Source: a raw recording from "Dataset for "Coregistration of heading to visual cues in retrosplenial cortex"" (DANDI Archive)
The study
The authors image calcium activity in the retrosplenial cortex of awake, head-fixed mice inside a round chamber with visual cues on its wall, to ask how this cortex relates the sense of heading to visual landmarks. Heading relative to the wall is changed by a motor, by the mouse's paws or by turning the mouse.

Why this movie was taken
It is one of many recordings in the collection and was not chosen for what it shows. Female mouse SKKS125 stands on a still false floor while a motor turns the wall (first rotation block; lighting follows the protocol and is not detailed). Excitatory neurons express GCaMP6s (Slc17a7-Cre), brighter when calcium rises with firing. Single two-photon panel, 1.36 µm per pixel, about 650 µm across. 150 frames, 0.4 s apart, 0 to 59.6 s; each averages 4 raw frames. Heading starts at 242 degrees and advances about 21 degrees per second, with a stop near 150 degrees at about 30 to 34 s and a brief slowing near 50 s. Full turns end at 17.2, 39.2 and 57.1 s. Cue positions were not recorded. Sideways motion was corrected, but focus shifts remain; light smoothing, fixed contrast. Only the first part of a longer recording is shown; the picture may be rotated or mirrored.

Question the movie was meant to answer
Does the activity of individual neurons vary with heading as the wall turns, and is any such pattern repeated from turn to turn?

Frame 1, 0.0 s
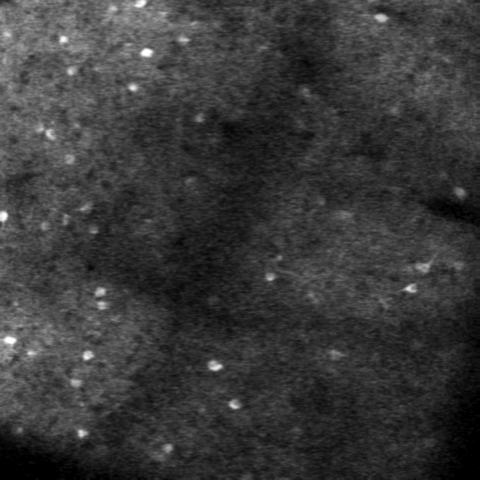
Excitatory neurons of the retrosplenial cortex fill this field, a region known from other work to receive visual input and head-direction signals from the anterior thalamus, and so able to tie the sense of heading to landmarks. When one of these cells fires, calcium enters through voltage-gated channels and binds GCaMP6s, which brightens within a few hundred milliseconds and fades over a second or more, so its glow trails the spikes. Here the mouse stands still while the wall turns, so its vestibular organs report no rotation; any heading pattern would have to come mainly from the moving cues, perhaps mixed with arousal or movement. At 21 degrees per second, that lag could shift an apparent preferred heading by some tens of degrees.

At heading 242 degrees, a few dozen cell bodies stand out from a diffuse glow of dendrites and axons, while most neurons are probably too dim to see. Several somata are rings or crescents because the sensor is kept out of the nucleus, and two cells show short processes. Broad dark bands are probably shadows of surface vessels. One frame cannot separate active cells from those with high resting calcium or strong expression; only changes that recur at the same heading would suggest tuning.

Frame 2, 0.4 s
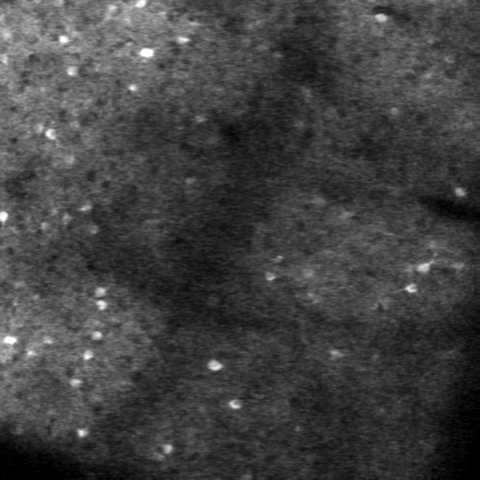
Many neurons, and the tissue between them, brightened together in this step, so it says little about any one cell's heading preference. While heading advanced only about 9 degrees, to roughly 251, the diffuse glow of dendrites and axons rose by about 15 percent across the field, and about a dozen somata brightened clearly while none fell as far. The strongest was a soma almost invisible before, in the cluster near the dark corner; GCaMP6s can brighten this fast, so it probably fired. One crescent sharpened and more of a branched cell's process came into view, whereas a few somata dimmed slightly.

A depth shift is possible but poorly supported, because the small dark spots, probably unlabelled cell bodies, nuclei or vessels cut across, kept their pattern about as well as between most frames. Shared arousal or visual drive could raise so many cells and neurites at once. So could the start of acquisition: another mouse's recording that also begins at its first frame brightened similarly in its first step, while three clips taken from later in their recordings did not.

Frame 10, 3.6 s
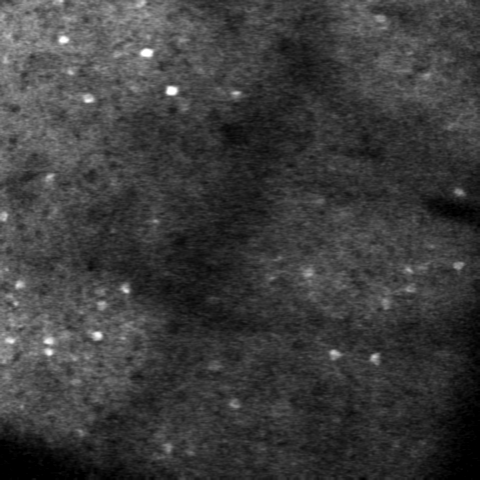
Different excitatory neurons fired in succession as heading swept from about 250 to 320 degrees, leaving a changed set of bright cells. On the vessel-free side, one soma lit up by 0.8 s, peaked around 1.6 to 2.0 s and then dimmed a little, while a neighbour emerged at 2.0 s and was very bright by 2.4 s. The newcomer near the dark corner kept brightening and stayed lit, and another cell beside an already active one joined by 3.2 to 3.6 s. Meanwhile, the earlier crescent, the branched cells and several other somata faded over one to three seconds.

Staggered rises with slower decays fit spike-driven calcium influx and its later clearance, and a focus shift would not easily time neighbours so differently. The general glow of neurites also rose until about 1 s and then fell slowly, so a shared change in arousal or drive may lie beneath the separate events.

Heading tuning, moving cues or a response to rotation could all produce this sequence; the same headings return at roughly 18 to 21 s.

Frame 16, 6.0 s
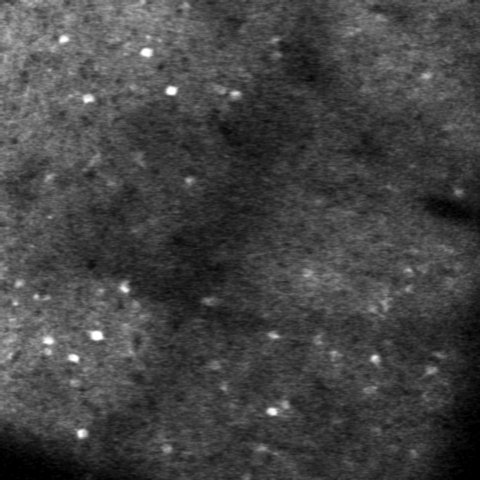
A new group of excitatory neurons became active as heading passed from about 318 through 0 to 8 degrees, while earlier ones fell silent. The turnover was staggered at first: in the cluster toward the dark corner, one soma rose from 4.0 s, stayed bright until about 5.2 s and faded, while the cell just beside it had dimmed by 4.8 s. Then, at 5.6 to 6.0 s, several widely separated somata rose nearly together, two in or beside that cluster and one, with a fainter neighbour, across the vessel shadow.

Such a joint rise could reflect shared heading or cue input, but arousal, movement or a focus shift could also synchronise distant cells. Focus seems less able to explain it all, because the brightest cells and the sharp vessel shadow changed little. Those brightest cells have stayed bright through about 125 degrees, suggesting broad activity or high baseline fluorescence rather than narrow tuning. The late group's heading returns near 22.5 to 23 s.

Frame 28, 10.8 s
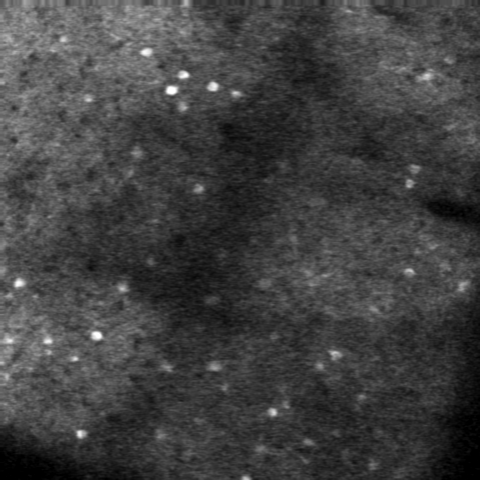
Excitatory neurons kept handing activity on as heading moved from about 11 to 115 degrees, and the clearest newcomers lie within tens of micrometres of one persistently bright cell. One neighbour was glowing by 7.6 s (about 46 degrees), very bright by 8.4 s and still bright at 10.8 s; a dimmer one built up until about 10 s; a third sharpened into a bright soma by 9.2 s. The persistent cell barely changed, so local focus drift is a poor explanation, and separate spike-driven calcium rises are more likely.

Meanwhile two bright somata on the same side dimmed over about two seconds, so not every bright cell reflects a high baseline, although several have stayed bright through about 230 degrees. Another soma rose near the dark corner. Several faint somata weakened and then brightened together around 8.0 s, which fits focus or arousal better than tuning.

The newcomers' prolonged glow could mean broad tuning, sustained firing or slow calcium decay; their onset headings return near 25 to 26.5 s.

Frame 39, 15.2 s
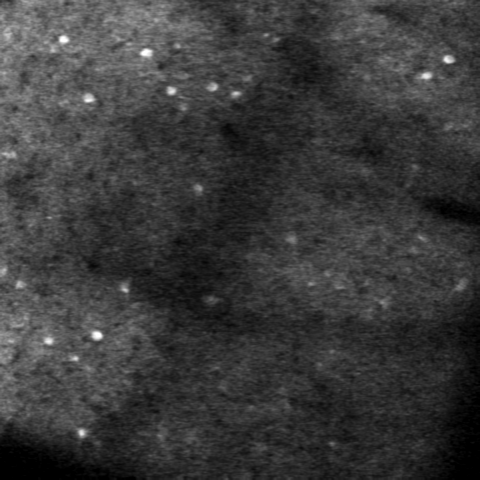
Activity passed to another set of excitatory neurons as heading went from about 115 to 210 degrees, but focus shifted too. On the vessel-free side, one newcomer near the persistently bright cell faded by about 12.4 s, while another was brightest at 11.6 to 12.4 s and then dimmed, as expected when firing stops and calcium is cleared at different times. Farther out, one soma was bright by 12.4 s; another on that side and two across the vessel shadow strengthened between 12.8 and 14.4 s.

Near the dark corner, a bright soma dimmed by 12.8 s and recovered by 14.4 s along with a small neighbour, while a third cell nearby brightened early. That pair may share input, but a depth shift could also link them. Many faint somata across the vessel shadow faded together and the pattern of dark spots changed at about 12.4 to 12.8 s, favouring depth for those losses.

Heading 150 returns during the stop at 30 to 34 s, which can test whether the late risers follow heading or cue motion.

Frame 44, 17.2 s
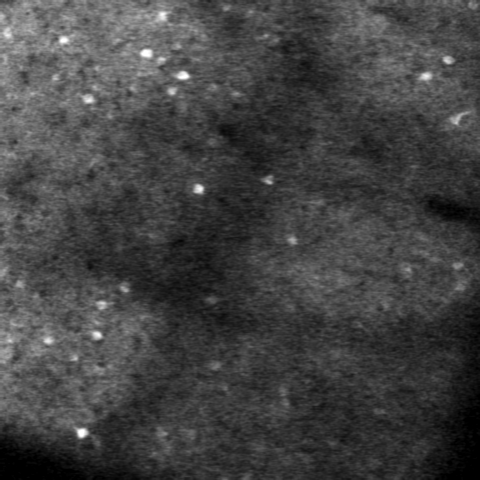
Another set of excitatory neurons became active as heading went from about 210 to 244 degrees, completing the first turn. Near the persistently bright cell, one soma rose from 15.6 s and was very bright by 16.8 s, while two cells just beyond it faded over one to two seconds. Within the vessel shadow, one soma stayed moderate until 16.4 s, then brightened sharply by 16.8 s, and another built up gradually from 16.0 s. A cell with a curved process appeared across the shadow at 16.4 s and strengthened; others followed on the vessel-free side and near the dark corner. These unequal onsets beside steady cells favour firing over focus.

At 17.2 s about a dozen cells rose in one step and the glow of neurites rose by about 15 percent, with little change in the dark spots. Arousal or a shared visual drive could do that on top of the separate risers.

The cell with the curved process is not one of the branched cells seen at 242 degrees at the start, which lie elsewhere and are faint now. The return to the starting heading therefore brought up a largely different set; these headings come back near 37 to 39 s.

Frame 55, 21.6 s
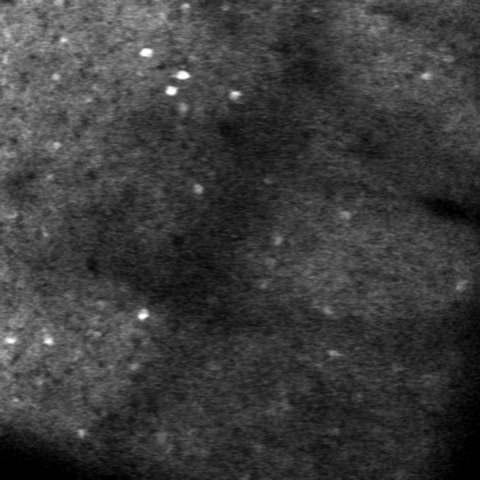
Activity moved to another set of excitatory neurons as heading went from 242 to about 334 degrees in the second turn. Beside the persistently bright cell, one soma that was already bright strengthened a little, while another that had dimmed intensified from about 19.2 s and was very bright by 20.4 s; a dimmer neighbour rose with it. Near the dark corner, one soma built up from 17.6 s and another was bright by about 19.6 to 20.0 s, as several others there faded. The branched cell had largely faded by 18.8 to 19.2 s.

The gradual rises, alongside opposite changes in nearby cells, fit spike-driven calcium entry into some cells and clearance from others. The general glow fell toward 21.6 s, so shared drive may account for part of the last dimming.

Most of this sequence does not repeat the first turn: the branched cell and the dark-corner risers are different cells from those active at these headings before. The exception is the intensifying soma beside the persistent cell, which also rose near 285 to 295 degrees in the first turn and now rose near 290 to 310. That is compatible with heading or cue tuning, but it is one cell among many and two passes are few; the next test is at 39 to 43 s.

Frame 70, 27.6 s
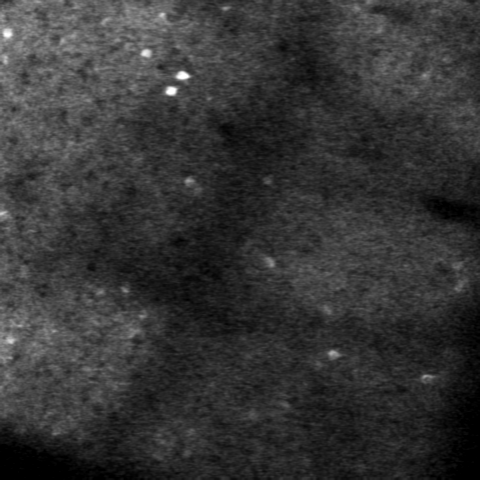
Excitatory neurons continued to take turns as heading went from about 334 through 0 to 104 degrees, including an adjacent pair with separate time courses: one cell was already lit, its neighbour emerged at 22.0 to 22.4 s and brightened by 23.6 s, both glowed together for about two seconds, and at 27.6 s the neighbour outlasted it. Across the vessel shadow, one soma rose from 23.6 s, was very bright at 24.8 to 26.4 s, then dimmed. Near the dark corner, one bright soma faded early and another only after 25.6 s, while a third flared around 26.4 s.

Several somata appeared across the shadow at 24.4 to 24.8 s, when a sideways jump was corrected. The pattern of dark spots changed then too, so the mouse probably moved and depth or arousal could explain them, although two lingered to 25.6 s or later.

The first turn was not repeated here. The dark-corner and distant somata that rose together near 0 to 10 degrees then did not rise now, and no comparably strong newcomer appeared beside the persistently bright cell at 25 to 26.5 s; its neighbours were already bright from about 20.8 s. In the pair, the neighbour was also lit near these headings in the first turn, but the other cell was then silent. Heading alone therefore explains little of this turnover, unless sustained calcium hid renewed firing.

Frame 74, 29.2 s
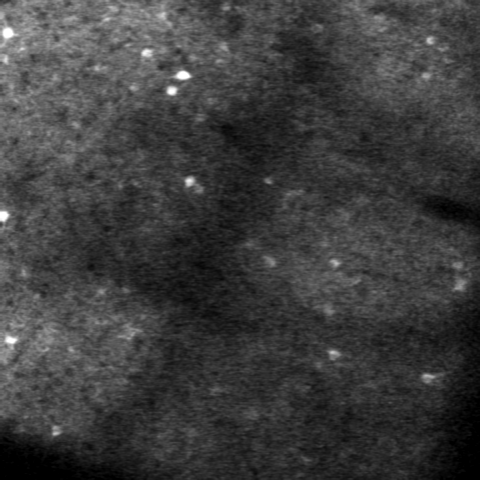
Another set of excitatory neurons became active as heading went from about 104 to 136 degrees, before the wall stopped. The strongest newcomer, at the outer edge of the vessel-free side, went from a faint crescent at 27.6 s to a very bright soma by 28.8 s and stayed lit. Elsewhere, one soma brightened steadily through 28.8 s, and another across the vessel shadow emerged at 28.4 s and strengthened. These graded, unequal rises probably reflect repeated spikes adding calcium faster than it is cleared.

A pair near the shadow brightened only at 29.2 s, along with several faint, distant somata. Arousal or slight depth movement could contribute to that joint rise, although the sharp vessel shadow and brightest cells held steady.

The edge cell was bright at the start of the first turn, from about 242 to 330 degrees, but dark when these headings passed at about 10 to 12 s. Its rise now is therefore not a repeat. Sustained glow through the coming stop would favour heading or cue position; fading would suggest motion or adaptation.

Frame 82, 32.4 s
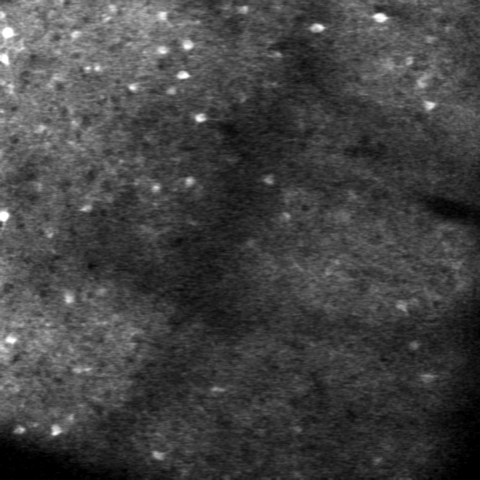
Excitatory neurons kept changing places even after the wall stopped near 150 degrees, so a sweep through new headings cannot by itself explain this turnover. Several cells active during the approach, mainly across the vessel shadow, faded by 30.8 to 31.2 s. One of two bright neighbours dimmed over about two seconds while its partner stayed lit, and just beyond them a soma that had been bright since the movie began faded to a faint trace by 32.4 s. Cessation of firing followed by calcium clearance would do this, perhaps because cue motion ended or the responses adapted.

New somata came on across the field in staggered order: one across the vessel shadow by 30.0 to 30.4 s, about a dozen at 30.8 to 31.2 s and others by 32.0 to 32.4 s. Delayed sensor signals could cover the earliest, but the later rises suggest a response to the stop, arousal or movement. Depth movement is a serious alternative for part of this exchange, because the pattern of small dark spots also drifted away from that before the stop between about 30.8 and 32.4 s.

The bright edge somata stayed lit for over two seconds into the stop, which is compatible with firing tied to heading or cue position, though high baseline fluorescence would look similar.

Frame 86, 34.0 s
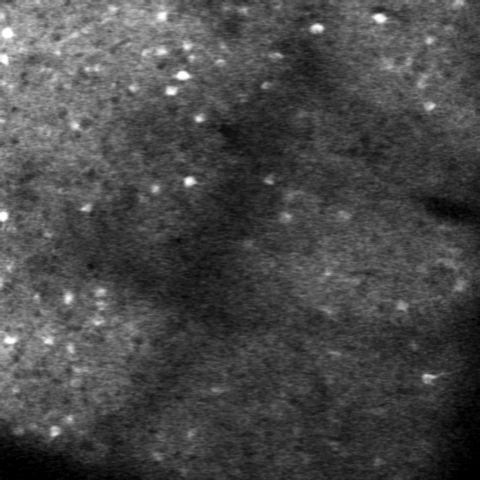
Excitatory neurons held a fairly stable pattern for most of the remaining stop, then many changed abruptly at 34.0 s, when the wall was about to restart or had just restarted. Through 33.6 s most bright somata persisted; across the vessel shadow, one flared near 33.2 s and faded, while another emerged and stayed.

Within the next 0.4 s, about 20 somata brightened together, on the vessel-free side, toward the dark corner and, with one cell's process, across the shadow, and the glow of neurites rose by about 8 percent. Several of these risers had been faintly visible throughout, so spike-driven calcium entry is plausible, perhaps triggered by motion onset or by arousal from the motor. Heading had barely changed, so tuning alone is a poor explanation.

Yet five somata dimmed clearly in the same step, by up to about a third, which is quick for ordinary calcium clearance. The dark spots did not break their pattern in this step, although they drifted slowly over the surrounding second, so depth movement probably added only a little. Gradual decay of the newcomers would favour firing.

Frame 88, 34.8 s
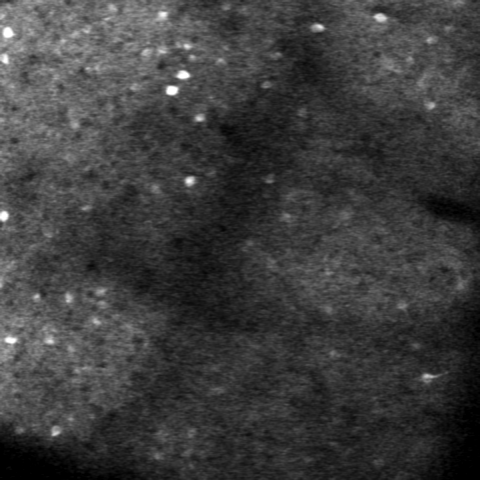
The excitatory neurons that lit up together at 34.0 s began to dim at a pace GCaMP6s allows, which favours a brief shared burst of firing. On average about two thirds of the rise was left by 34.8 s, and most of the risers still kept more than half of it. They look fainter than that, because the diffuse glow of dendrites and axons also fell by about 16 percent across the field, which suggests that activity in local neurites subsided too. Motion onset or arousal could start such a burst. The dark spots changed little between these frames, so the tissue settling back in depth is a weaker explanation, though it may affect the faintest cells.

One neuron went the other way: beside a steadily bright cell, its soma intensified further by 34.4 s and stayed very bright, which favours continued firing. A few others also strengthened slightly, and the cell with a process remained visible. Heading was still close to 150 to 158 degrees, so these rises cannot yet be credited to tuning.

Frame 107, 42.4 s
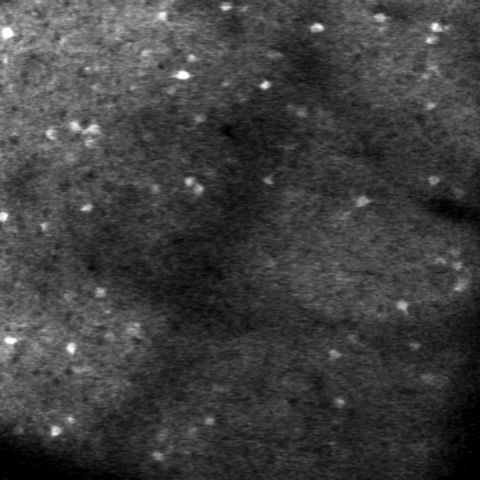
Excitatory neurons handed activity on again as the wall carried heading from about 158 through 242 to 312 degrees. The soma that intensified after the stop stayed very bright at 36.0 s, weakened from 37.2 s and was faint by 42.4 s, while its persistent neighbour held steady. That decline over several seconds fits less firing and calcium clearance rather than focus. The cell with a process across the shadow faded too.

Other cells took over in order. One soma by the vessel shadow built up from 36.0 s and stayed bright; one toward the dark corner was bright by 38.4 s. On the vessel-free side, three close neighbours emerged from 38.4 s and strengthened together, with a fourth by 42.4 s, perhaps through shared input.

A cell with a curved process was active across the shadow from about 36 to 42 s, but it and the vessel-shadow soma are not the cells that were active near 200 to 240 degrees at the end of the first turn; both were dark then. The same headings have therefore recruited different neurons. Several distant somata joined together at 41.2 s, while the glow of neurites rose slightly, so arousal could contribute.

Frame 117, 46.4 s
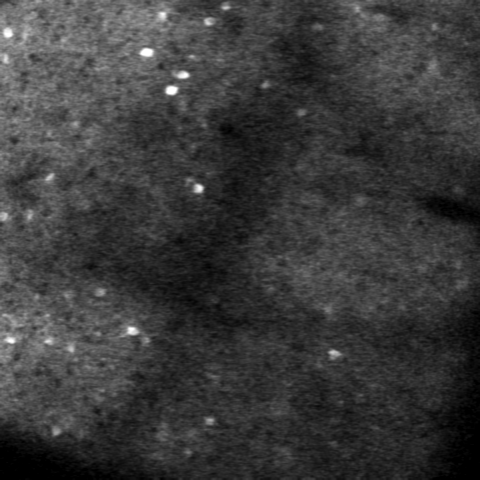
Excitatory neurons handed activity on as heading went from about 312 through 0 to 36 degrees, but the tissue also moved in depth partway through. Before that movement, two neighbours of the persistently bright cell, one dimly visible by 43.6 s, became very bright by 44.4 s and stayed lit, which suggests strong, sustained firing. One of them is the soma that was bright through the first 30 s and faded during the stop. The four-cell cluster on the vessel-free side, brightest near 42.4 to 43.6 s, faded unevenly over about three seconds.

Between 44.4 and 45.6 s more than twenty cells dimmed and others appeared, while the pattern of dark spots changed more than at any other time, so the mouse probably moved. Much of the loss across the vessel shadow belongs to this shift.

In the adjacent pair, both cells were bright at 44.0 s, then the first weakened while its partner strengthened and outlasted it. This is the reverse of the second turn, when at similar headings that partner was lit first and the other took over, so it is not a repeated order; a depth shift may also have shaped it. The other newly bright neighbour of the persistent cell is a better candidate: it rose near 290 degrees in the first turn, near 300 in the second and near 345 now. A dark-corner soma brightened by 43.6 s and stayed fairly bright.

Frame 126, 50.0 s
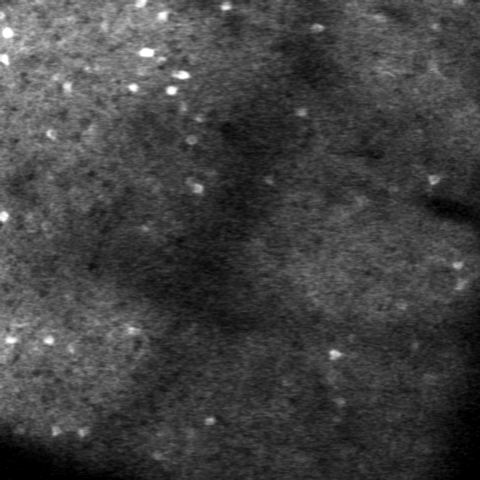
Excitatory neurons kept handing activity on as heading went from about 36 to 105 degrees. Near the group of very bright somata, one cell emerged at 47.6 s and built up over two seconds while its bright neighbours held, as expected if repeated spikes add calcium faster than it is cleared. A crescent-shaped soma farther out strengthened more slowly, and across the vessel shadow one soma rose from about 47.6 to 48.0 s and another by 48.8 s. Meanwhile, two somata on the vessel-free side faded and a dark-corner cell weakened gradually.

One edge soma doubled in brightness at 49.2 s, and the edge cell that had risen from about 112 degrees in the second turn climbed again, from moderate to very bright, by 50.0 s near 85 to 105 degrees. That is recurrence across two passes only, because the same cell was dark at these headings in the first turn and bright at many others since.

Several more somata appeared at 49.6 to 50.0 s, including a faint ring-shaped cell, as the general glow rose by about 8 percent. This falls near the wall's brief slowing, so motion change or arousal could contribute; the dark spots and the sharp vessel shadow held.

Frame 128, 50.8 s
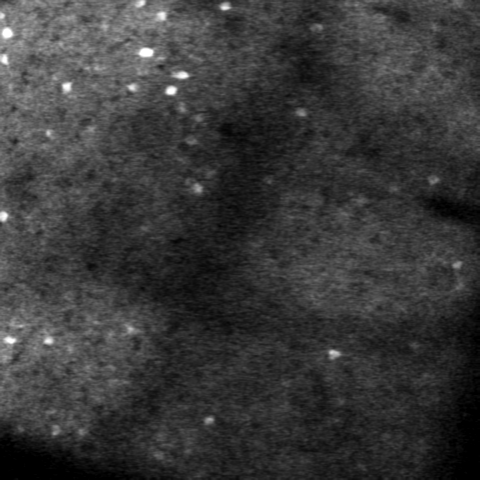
The shared brightening of excitatory neurons near the wall's brief slowing subsided within 0.8 s. The diffuse glow of dendrites and axons fell by about 13 percent, back to its earlier level, and many faint somata near the dark corner and across the shadow weakened with it; the ring-shaped cell lost some contrast. Both the rise and the fall are widespread and the dark spots kept their pattern, so a brief common drive, such as arousal or the change in wall speed, explains this better than depth movement. Local neurites contribute to that glow, so some faint somata may owe part of their change to it.

One soma on the vessel-free side, just emerging at 49.6 s, brightened further by 50.4 s and held, against the general dimming, so continued spiking and calcium entry is likely there, while a nearby bright cell and the crescent-shaped one declined. The brightest cells barely changed. Heading moved only to about 113 degrees, so this interval says little about tuning.

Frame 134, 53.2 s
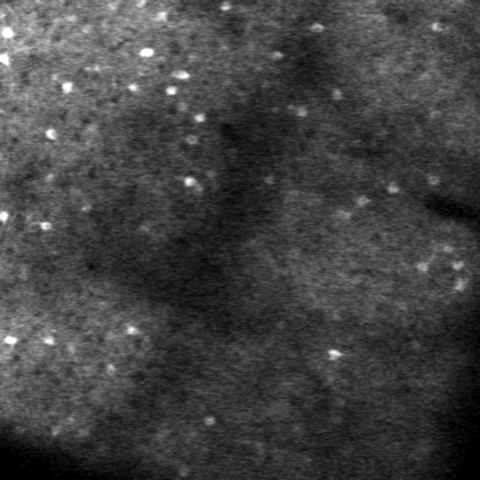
A new group of excitatory neurons became active, in staggered order, as heading went from about 113 to 161 degrees. On the vessel-free side, one soma brightened steadily from 51.6 s, another beside the vessel shadow rose from 52.4 s, and a third was faint at 52.0 s but bright by 53.2 s. In the adjacent pair, one cell faded while its partner emerged from about 52.0 s and overtook it. Such opposite changes between touching neighbours fit spiking in one and calcium clearance in the other, rather than focus.

Across the shadow, several somata also strengthened gradually, one from 51.6 s and others by 52.4 to 53.2 s. The ring-shaped cell sharpened again, while the brightest cells held steady.

Two of these risers, the pair's emerging cell and the soma beside the vessel shadow, also rose near 136 to 150 degrees in the second turn, just before and during the stop. With the wall now moving, that match hints that heading or cue position, not only the stop, could have driven them. Both were dark at these headings in the first turn, however, so the match covers two passes of three.

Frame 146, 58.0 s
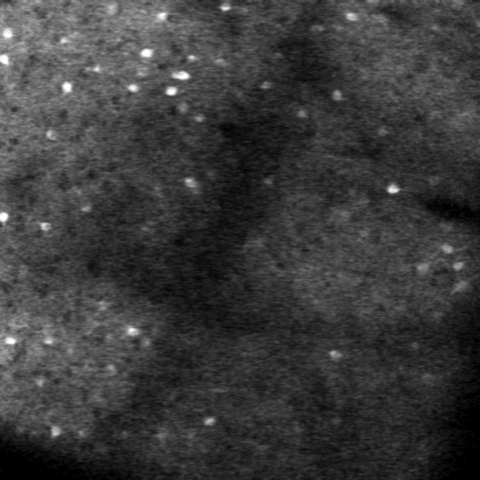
Excitatory neurons handed activity on again as heading went from about 161 through 242 to 259 degrees, completing the third turn. About 20 somata, spread over the field, brightened in one step at 54.4 s with a small rise in the glow of neurites and no break in the dark-spot pattern. The wall was turning steadily, so motion onset is not needed for such a joint event; arousal or another shared input is likelier.

On the vessel-free side, a soma that was very bright through 54.8 s dimmed steadily to a faint ring, and another nearer the vessel shadow faded over several seconds. Brighter neighbours held, so reduced firing and calcium clearance explain these losses better than focus. Across the shadow, a soma near the sharp vessel shadow, building since about 51 s, brightened further by 54.0 s and stayed bright, suggesting sustained firing, while another rose from 53.2 s and was gone by 57.2 s. A soma far across the shadow faded over about two seconds, and one near the vessel shadow flared at 57.6 s.

A soma within the vessel shadow emerged by 56.0 s, near 222 degrees, and a small one joined the bright cluster by 56.8 s. The vessel-shadow soma was also active at 200 to 240 degrees in the second turn, then more strongly, but it was silent throughout the first, so this is recurrence in two passes.

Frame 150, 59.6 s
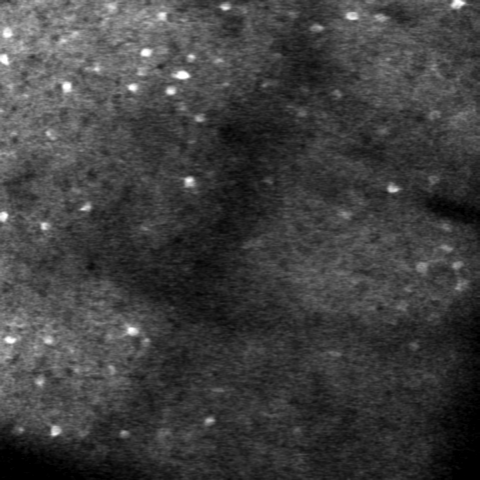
Excitatory neurons began another handover as heading went from about 259 to 290 degrees, early in the fourth pass. On the vessel-free side, one soma brightened by 58.8 s and stayed lit, while another dipped, then became bright by 59.2 to 59.6 s. In and beyond the vessel shadow, two somata rose from 58.4 s, and an edge cell flared by 59.6 s. Meanwhile, a lone soma far across the faded side of the shadow kept dimming, as expected when firing falls and calcium is cleared.

The branched cell across the shadow also faded gradually: its soma dimmed first, its process was still visible at 58.4 s and had nearly gone by 58.8 s. That is slow enough for calcium clearance, and the dark spots did not change much, so depth need not be involved. This cell also faded after 242 degrees at the start of the movie, but it was dim when the second turn began and again when the third began, so it does not follow heading consistently.

Across the three turns, activity clearly changes cell by cell, but traces of matched cells show no repetition with heading beyond chance over the population. Tuning in a few cells would need more turns, with arousal and depth controlled, to establish.

